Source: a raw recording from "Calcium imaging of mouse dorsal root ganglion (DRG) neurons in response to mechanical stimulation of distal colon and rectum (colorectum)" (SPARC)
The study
The authors remove mouse colorectum with its spinal nerves and dorsal root ganglia (DRGs, T12 to S1) still attached, keep them in 32–34°C Krebs solution, and image whole ganglia while stimulating the colorectum mechanically (distension, mucosal shear) and then chemically. The aim is to characterize the chemosensitivity of colorectal afferents and map where their cell bodies lie.

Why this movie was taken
It is one of many recordings, not selected for its content. It shows the L2 DRG of mouse 20201006 (saline group; sex and age not given). VGLUT2-Cre x Ai95D mice express the calcium sensor GCaMP6f (brighter when calcium rises) in VGLUT2 sensory neurons. The file name indicates graded distension, steps from 15 to 60 mmHg; 'Lyr2' is unexplained, possibly a focal layer. Left: widefield fluorescence, reduced in size. Right: the same field aligned, showing each spot's rise over baseline relative to its surroundings (black none, white 6%), lightly smoothed; it hides field-wide changes, and movement, focus shifts or debris can light it up. 175 frames, one in 7 of 1225, so brief events can be missed. Complete recordings of this series last about 30–35 s; frame times, stimulus onsets and scale are unknown. Only a small share of a ganglion's neurons serve the colon.

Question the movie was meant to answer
Do any neurons in this ganglion change their calcium signal during colorectal distension, and if so, which, where and when?

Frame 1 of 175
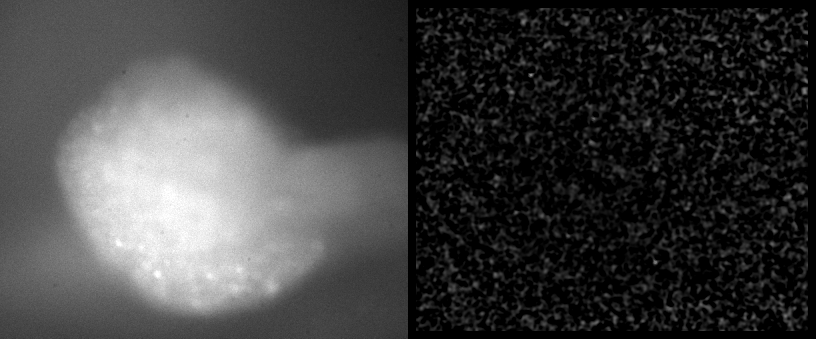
The L2 dorsal root ganglion holds the cell bodies of spinal sensory neurons, each sending one axon branch to the periphery and another to the spinal cord. A few of these neurons probably serve the colorectum, while most serve other tissues such as skin and muscle. In colonic afferents, stretch of the gut wall opens mechanically gated channels in the endings, and spikes travel up the axon. Spikes that invade the soma open voltage-gated calcium channels, and GCaMP6f brightens within a fraction of a second, then fades more slowly as calcium is cleared. Graded distension therefore asks which somata fire, and at what pressure if the steps can be timed.

At this moment the ganglion appears quiet. Its rounded body glows, with a nerve or root leaving one side, and small bright somata stand out along part of its margin. That steady glow reflects sensor expression, resting calcium and light from out-of-focus cells, so the brightest somata are not necessarily firing; some may simply express more sensor or be injured cells with high calcium. The change map carries the same fine grain over the ganglion and the empty bath, which is noise. No neuron shows a distinct calcium rise yet, and whether distension has begun is unknown.

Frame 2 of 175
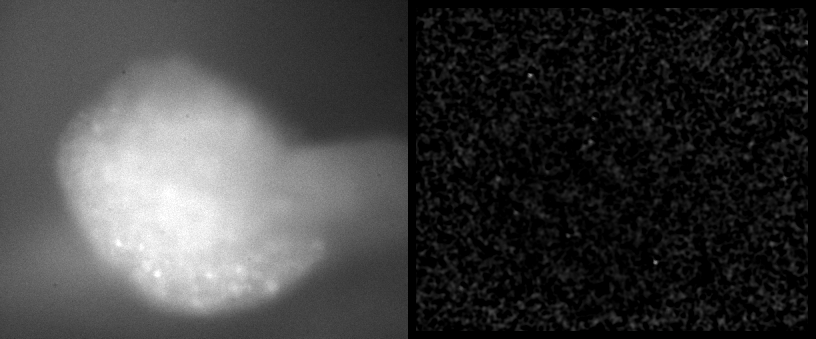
The ganglion stays quiet: no soma shows a calcium rise that stands out from noise, and the bright cells along the margin keep their places and brightness. If this recording has the usual length, only about 0.2 s has passed. GCaMP6f could report the start of a spike burst in that time, so the sampled neurons probably were not firing strongly, though a single spike or a deep, blurred soma could go unseen.

The few pinpoints in the change map are probably not neurons. They are smaller than the visible somata, and several coincide with dark specks of dust, including one over the empty bath. Such specks light up when the tissue sits at a slightly different place over fixed dust than in the map's baseline. The ganglion itself does not move measurably between these two frames, so nothing here shows a tug through the nerve or the start of distension.

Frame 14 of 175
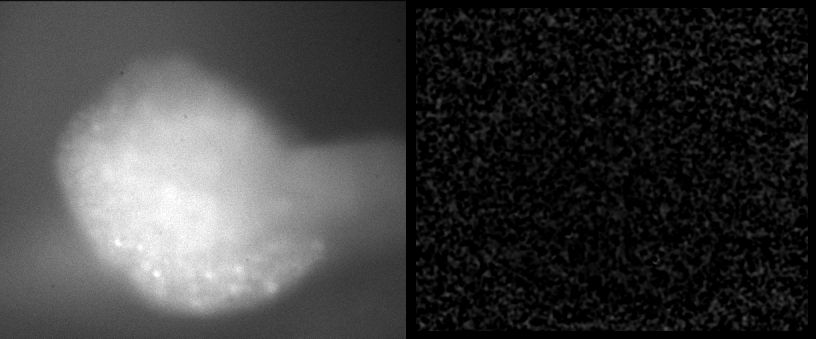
The ganglion's neurons are still quiet, but the tissue makes its first quick move. At about 1.5 s, if the recording has the usual length, the ganglion slides toward its nerve and a little across it, by roughly a fifth of a soma diameter, and is still displaced at the end of the interval. The abrupt start argues against slow drift. It could be the first tug of a distending colon through the attached nerve, but bath flow is not excluded.

No soma develops a calcium rise that builds or holds above the noise, and the bright marginal neurons look unchanged. Less than 1 s has passed since the move, so only a brisk, early afferent response in focus is argued against.

The earlier pinpoints fade just as the tissue moves relative to the dust, which supports the motion explanation. The one among the marginal somata lasts longest, but it is smaller than its neighbours, so it is probably not a neuron.

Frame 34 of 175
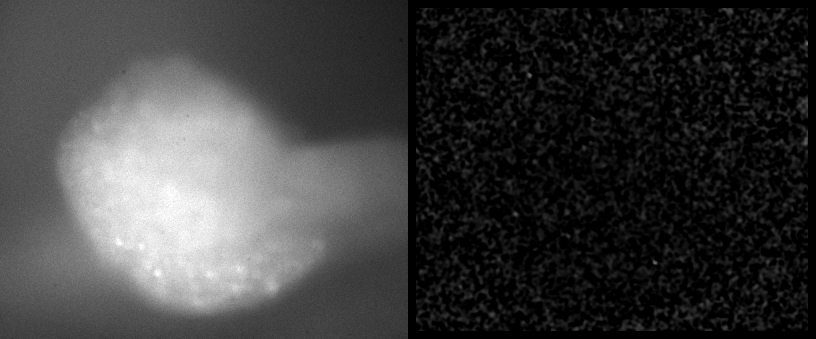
The ganglion's visible neurons remain at rest while the tissue holds its displaced position and then is released. The hold began early in the recording and ends within about two sampled moments near the end of this interval, so it lasted roughly 4 to 4.5 s if the recording has the usual length. The ganglion then returns most of the way to where it started. In a similar mouse preparation, each distension pressure was held for 5 s [PMC6513768], so this may have been the lowest pressure step, although no pressure trace confirms it.

No soma brightens and holds above the noise, and the bright marginal cells keep the same pattern. An in-focus, low-threshold afferent firing steadily through the hold should have accumulated somatic calcium. A sparse response in a deep, blurred soma could be missed.

The pinpoints, including the one among the marginal somata, stay weak during the hold and return together on release. They therefore follow the tissue's position over dust rather than a calcium transient.

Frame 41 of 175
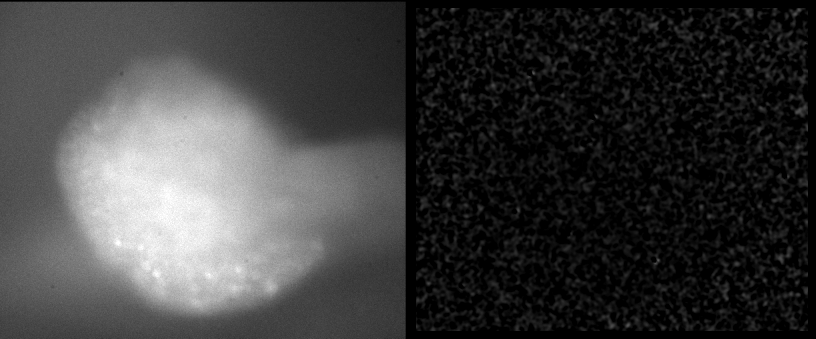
The ganglion's visible neurons stay at rest, and near the end the tissue is displaced for a second time. After about 1.5 s near its starting position, if the recording has the usual length, the ganglion jumps within one sampled interval in the same direction as before, and already farther. The time is about 7 s. A repeated, sudden and larger move is hard to explain by drift and suits a second, stronger pull from the colon, though nothing in the view reports pressure.

No soma brightens and holds above the noise, and the bright marginal cells keep their relative brightness. Only two sampled frames follow the jump, so they say little about its effect on colonic afferents. The rest before it shows no delayed response to the first displacement.

As the tissue moves, the recurrent pinpoint among the marginal somata weakens and breaks up. It lies beside a dark speck, which supports dust and motion over a calcium transient.

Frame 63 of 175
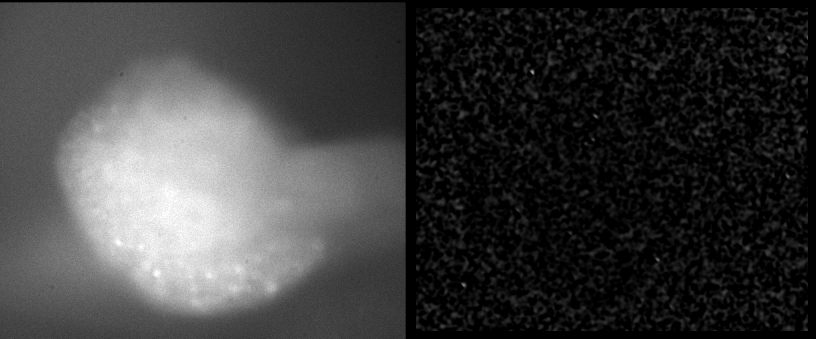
The ganglion's visible neurons show no calcium response while the second displacement is held. The tissue stays about a third of a soma diameter from its starting place, creeping slightly farther, for the whole interval of about 4 s if the recording has the usual length. The hold began with a jump, so drift does not explain it; a steady pull through the nerve, perhaps from a distended colon, does.

No soma-sized rise builds or holds, either among the bright marginal cells or in the blurred interior. Sustained spiking in an in-focus colonic afferent should have raised its somatic calcium by now, so such cells are probably absent here, below threshold or firing too sparsely to detect.

Several pinpoints strengthen and persist together over ganglion, nerve and bath, the clearest ones beside dark specks. Neurons cannot explain a spot in the bath, so these mark dust seen against displaced tissue.

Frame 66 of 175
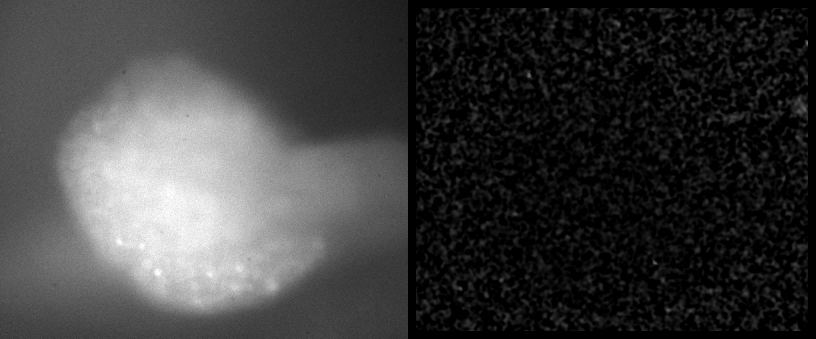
The ganglion's visible neurons stay silent as the second displacement is released. If the recording has the usual length, about half a second passes, and no soma builds a calcium rise.

The ganglion slips back toward its starting position within one sampled interval, after a hold of about 4 to 5 s, close to the length of the first. Most pinpoints fade as it does, as expected for dust seen against moving tissue. Two similar holds of increasing size fit pressure steps in the colon better than irregular flow, though they do not prove them.

As the tissue slips back, a diffuse patch brightens at the far end of the nerve, followed by a fainter streak nearer the ganglion. Both lie just outside the nerve's blurred upper margin, over dim bath. The nerve had been bent very slightly against the ganglion during the hold and now straightens, which could light its edge; the recording's own alignment changes at the same moment and could also do so. Calcium in firing axons would be expected inside the nerve instead.

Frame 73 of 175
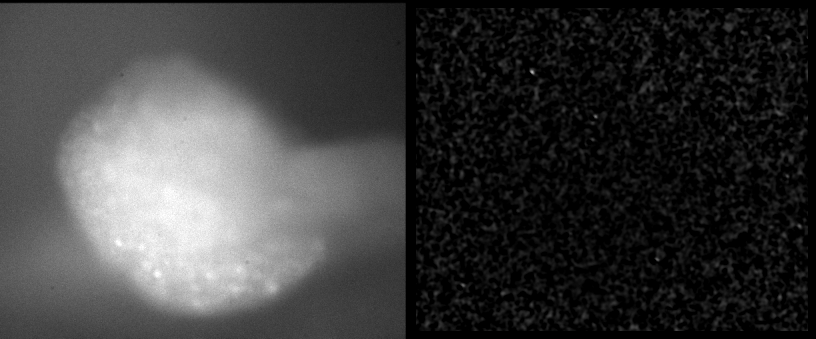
The ganglion's visible neurons still show no calcium response, and at the end the tissue is displaced for a third time. If the recording has the usual length, a little over a second passes, and no soma-sized rise builds among the bright marginal cells or in the interior. Any colonic afferents in focus are therefore probably silent or firing too sparsely to detect.

The nerve's upper margin gives up its extra signal. The streak near the ganglion fades first, while the patch at the far end weakens, wavers along the margin and is lost by the last frame. Calcium in axons should not wander like this, so slight nerve movement or an alignment effect remains likelier.

The third jump takes one sampled interval, follows about 1.5 s of rest, and starts about 6 s after the second, much as the second followed the first. It carries the tissue farther than either. Pinpoints appear where dark specks had just been sitting. A regular, growing series suggests a programmed stimulus, probably distension steps, more than random flow or drift.

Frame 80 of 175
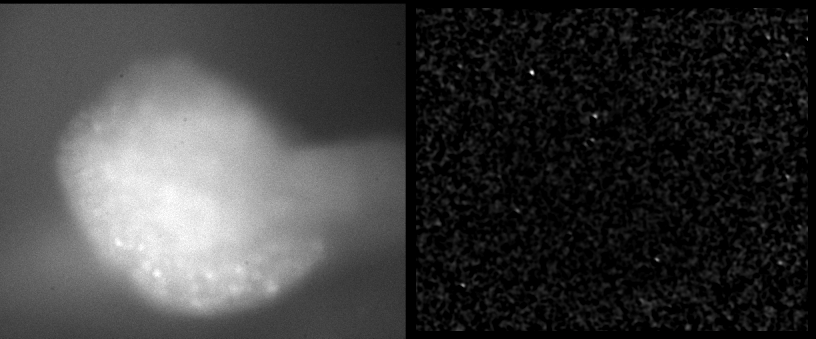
The ganglion's visible neurons remain silent while the third displacement is held. If the recording has the usual length, about 1.3 s has passed since the jump and 14 to 16 s in all. That is enough time for a strongly firing, in-focus afferent to build up somatic calcium, yet no soma-sized rise develops among the bright marginal cells or in the interior. Any colonic neurons in focus are still probably below threshold or firing too sparsely to detect.

The ganglion now sits about half a soma diameter from its starting place. Pinpoints strengthen over the first few frames and then hold, with others joining them in the open bath; several lie just to the same side of a dark speck, as expected if tissue moved beneath fixed dust. The nerve's upper margin shows no bright patch, yet the far nerve is shifted against the ganglion by a few hundredths of a soma diameter, slightly more than in the second hold. The pull therefore also flexes the nerve a little, as traction from the colon might.

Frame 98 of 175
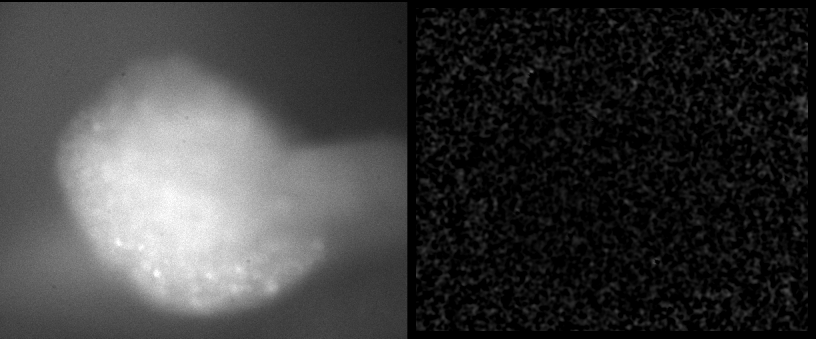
The ganglion's visible neurons stay silent while the third displacement is held and then released. If the recording has the usual length, a little over 3 s passes, reaching roughly 17 to 20 s. No soma-sized rise builds among the bright marginal cells or in the interior, so any colonic afferents in focus are probably below threshold or firing too sparsely to detect.

The hold lasts 4 to 5 s, like the second, and ends within about two sampled moments. The ganglion's movement toward the nerve is almost fully undone, but about a fifth of a soma diameter of its movement across the nerve remains, more than after the first two releases. Tissue that slackens or creeps under repeated traction would behave this way. One extra pinpoint over the interior strengthens midway, but it is smaller than a soma and vanishes with those over the bath. A faint patch returns just above the far end of the nerve, again on release, which fits the nerve straightening better than axonal calcium.

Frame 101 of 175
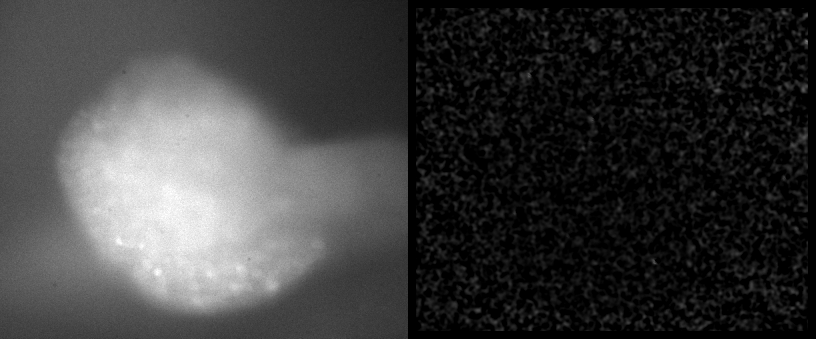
The ganglion's visible neurons remain silent, and the tissue stays near the position it slipped back to. If the recording has the usual length, only about half a second has passed. No soma-sized rise develops among the bright marginal cells or in the interior, so this brief interval adds little about distension, though an in-focus afferent starting a strong burst might already have begun to brighten.

The last pinpoints over the ganglion's upper part and among the marginal somata flicker and mostly fade, as expected if the tissue has nearly realigned with the dust. At the far end of the nerve, the faint patch does not hold one place: it weakens above the nerve while another appears nearer its upper margin. These patches barely exceed the noise, and their wavering favours slight nerve movement or noise at the edge of the aligned view over calcium in firing axons.

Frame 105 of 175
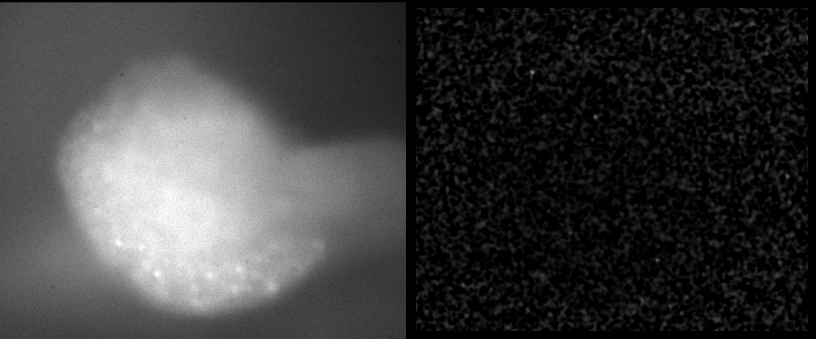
The ganglion's visible neurons stay silent, and at the end of the interval the tissue begins its fourth displacement. If the recording has the usual length, about 0.7 s passes, reaching roughly 18 to 21 s. No soma-sized rise builds among the bright marginal cells or in the interior, so the rest after the third hold brings no delayed response in the sampled neurons.

The faint patches at the far end of the nerve sink into the noise within the first few frames, so they give no sign of sustained axonal activity. Small pinpoints then appear together in the last frame: over the ganglion's upper part, its interior and the marginal somata, each next to a dark speck, and a weaker one over the nerve. The jump comes about 6 s after the third, keeping the spacing of the earlier ones. Such regularity probably reflects a timed stimulus pulling on the colon; contractions or pulsing flow would have to keep the same beat.

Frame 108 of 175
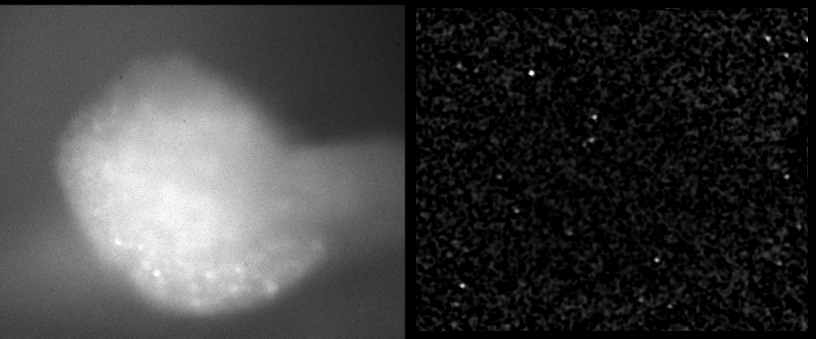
The ganglion's visible neurons remain silent while the tissue completes its fourth displacement, the largest so far. If the recording has the usual length, about half a second passes. The bright marginal somata keep their relative brightness, and no soma-sized rise begins there or in the interior. An in-focus afferent starting a vigorous burst might already have begun to brighten, but the interval is too short to exclude weaker or later firing.

The jump takes only about two sampled moments, then stops with the ganglion roughly three quarters of a soma diameter from its starting place. Pinpoints over ganglion, nerve and open bath strengthen together and then hold, as tissue sliding beneath fixed dust would produce. The far nerve also shifts against the ganglion more than in any earlier hold. Four displacements, each larger than the last, match the count and order of a 15, 30, 45 and 60 mmHg series, so this is probably the highest pressure, though no pressure record confirms it.

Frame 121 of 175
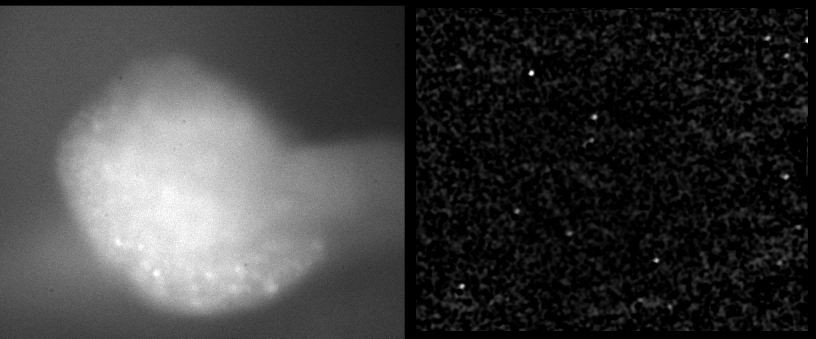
The ganglion's visible neurons remain silent while the largest displacement is held. If the recording has the usual length, a little over 2 s passes, reaching roughly 21 to 24 s. No soma-sized rise builds among the bright marginal somata or in the interior. A colonic afferent in focus that fires steadily at high, normally noxious pressure should have accumulated visible calcium by now, if this is the top distension step.

The hold creeps slightly farther, and the same pinpoints over ganglion, nerve and open bath persist. The ganglion's outer edge near the nerve side brightens by about 3% along a broad band, including one marginal soma, and did so less in the smaller holds. The band runs far beyond any cell and fits the edge spreading outward by less than a tenth of a soma diameter, so it is strain or tilt of the ganglion rather than firing. A faint patch comes and goes just above the far end of the nerve, over the bath, where small nerve movement or an edge effect is likelier than axonal calcium.

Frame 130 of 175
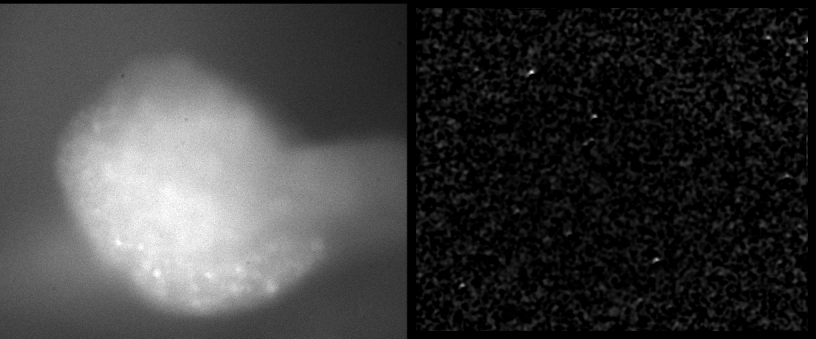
The ganglion's visible neurons remain silent to the end of the fourth hold, and its release begins. If the recording has the usual length, roughly 1.5 to 2 s passes, reaching about 22 to 26 s. No soma-sized rise builds among the bright marginal cells or in the interior. The hold has lasted 4 to 5 s, so an in-focus afferent firing steadily because of it should have accumulated visible calcium.

The tissue keeps its position for most of the interval, then slips quickly in the last frame. Pinpoints over ganglion, nerve and bath dim and narrow together as dust specks move back toward the places where those spots had been uncovered. The return is partial: movement toward the nerve is almost gone, while more than half of the movement across it remains. All four holds have now lasted about 4 to 5 s and ended abruptly. That uniform timing suits stepped distension, each about 5 s long in a similar preparation [PMC6513768], better than contractions or flow.

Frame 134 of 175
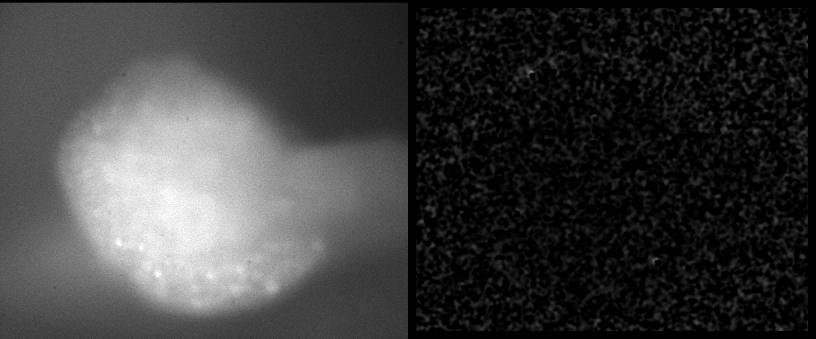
The ganglion's visible neurons remain silent as the tissue recoils from the largest displacement. If the recording has the usual length, about 0.7 s passes, reaching roughly 23 to 27 s. The bright marginal somata keep their relative brightness, and no soma-sized rise begins there or in the interior, so the release brings no detectable burst of firing in any neuron sampled here.

The return began quickly and now slows: pinpoints over nerve and bath fade within the first two or three sampled moments, while those at the ganglion's upper margin, in its interior and among the marginal somata shrink to faint crescents beside dust specks. The ganglion is still about a third of a soma diameter from its starting place, the largest remainder after any hold. A quick release with a slower tail is what viscoelastic tissue would do after a pull relaxes. A faint band along the ganglion's upper margin barely exceeds noise and is probably an edge effect of this movement.

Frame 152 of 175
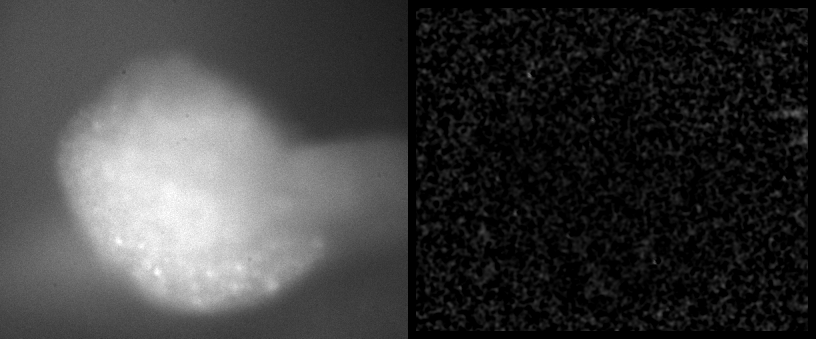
The ganglion's visible neurons remain silent while the tissue rests a little away from its starting position. If the recording has the usual length, a little over 3 s passes, reaching roughly 26 to 30 s. About a quarter of a soma diameter of displacement remains, so recovery from the largest pull has nearly stalled. The bright marginal somata keep their relative brightness, and no soma-sized rise holds there or in the interior. A neuron in focus that kept firing after the last release should have shown by now, so neither that pull nor its release left a detectable response.

No fifth jump arrives, although the earlier rhythm would have placed one about 1.5 s after the release. This fits a series limited to four steps.

Two diffuse patches stand out at the far end of the nerve in the last frame, one over the bath and one at the nerve's blurred upper margin. The ganglion does not jump then, but the recording's own alignment does, so an edge effect is likelier than nerve movement or axonal calcium.

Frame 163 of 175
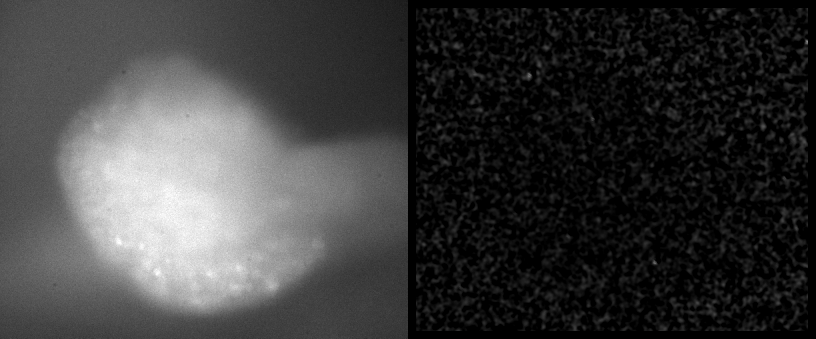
The ganglion's visible neurons remain silent and no new displacement comes for about 2 s more, if the recording has the usual length. The bright marginal somata keep their relative brightness, and no soma-sized rise builds there or in the interior. Only the familiar pinpoints beside dust specks flicker weakly.

The patches at the far end of the nerve weaken over the first one or two sampled moments and then barely exceed noise, so they give no sign of lasting axonal activity or nerve movement.

The absence of another displacement is informative. Four holds lasted about 4 to 5 s each, separated by rests of about 1.5 s, but this rest has now lasted roughly 6 to 7 s. A finished series of four timed pulls, such as graded distension steps, explains that better than steady pulsing flow or irregular contractions. If those were distensions, no visible L2 soma gave a detectable response.

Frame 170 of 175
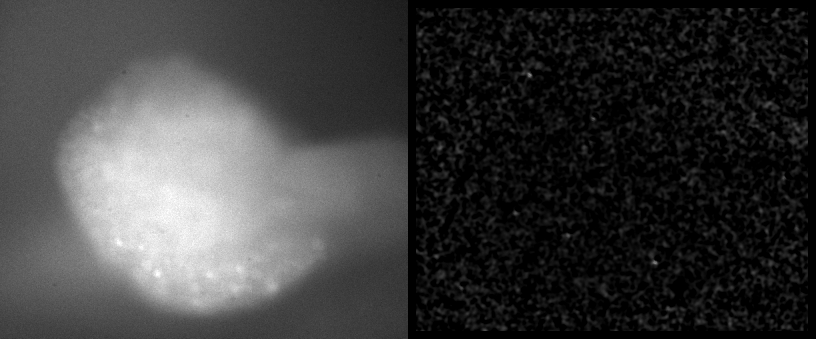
The ganglion's visible neurons remain silent for another 1.2 to 1.4 s, if the recording has the usual length, which takes it to roughly 29 to 34 s, close to its end. The bright marginal somata keep their relative brightness, and no soma-sized rise builds there, in the interior or along the nerve.

The tissue slowly recovers more of its original position: its remaining displacement falls to less than a tenth of a soma diameter. The pinpoints at the ganglion's upper part and among the marginal somata strengthen slightly as dust returns to where it lay at the start, so this is late elastic recovery, not calcium entry. The rest now lasts about 7 to 8 s, as expected after a finished series of pulls.

In other mouse work, colonic neurons were 3.3% of VGLUT2-lineage neurons in L5 to S1 ganglia [PMC6513768], and tracing from the distal colon found most in L6, fewer in S1 and T13 to L1, without listing L2 [PMC11263295]. The silence may only mean that none lies in focus here.

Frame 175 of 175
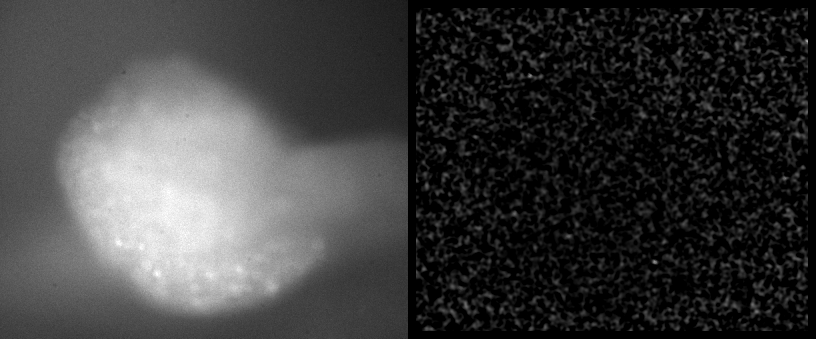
The ganglion's visible neurons are still silent when the recording ends, about 0.8 to 1 s later if it has the usual length. The bright marginal somata keep their relative brightness, and no soma-sized rise begins there or in the interior. The grain strengthens in the last frame over tissue and bath alike, so it is noise and not a late burst of firing.

The tissue stays almost back where it began, with no further jump. The pinpoints at the ganglion's upper part and interior fade, leaving mainly the one among the marginal somata. A faint patch at the nerve's far end barely exceeds noise and is soon lost.

Over the whole movie, the tissue was displaced and released four times, each time farther and for about 4 to 5 s, but no sampled neuron gave a convincing calcium response. The holds probably mark the four distension steps. If so, colonic afferents in this ganglion were probably absent, out of focus, below threshold or firing too sparsely to detect. The silence cannot show that L2 lacks distension-sensitive neurons.

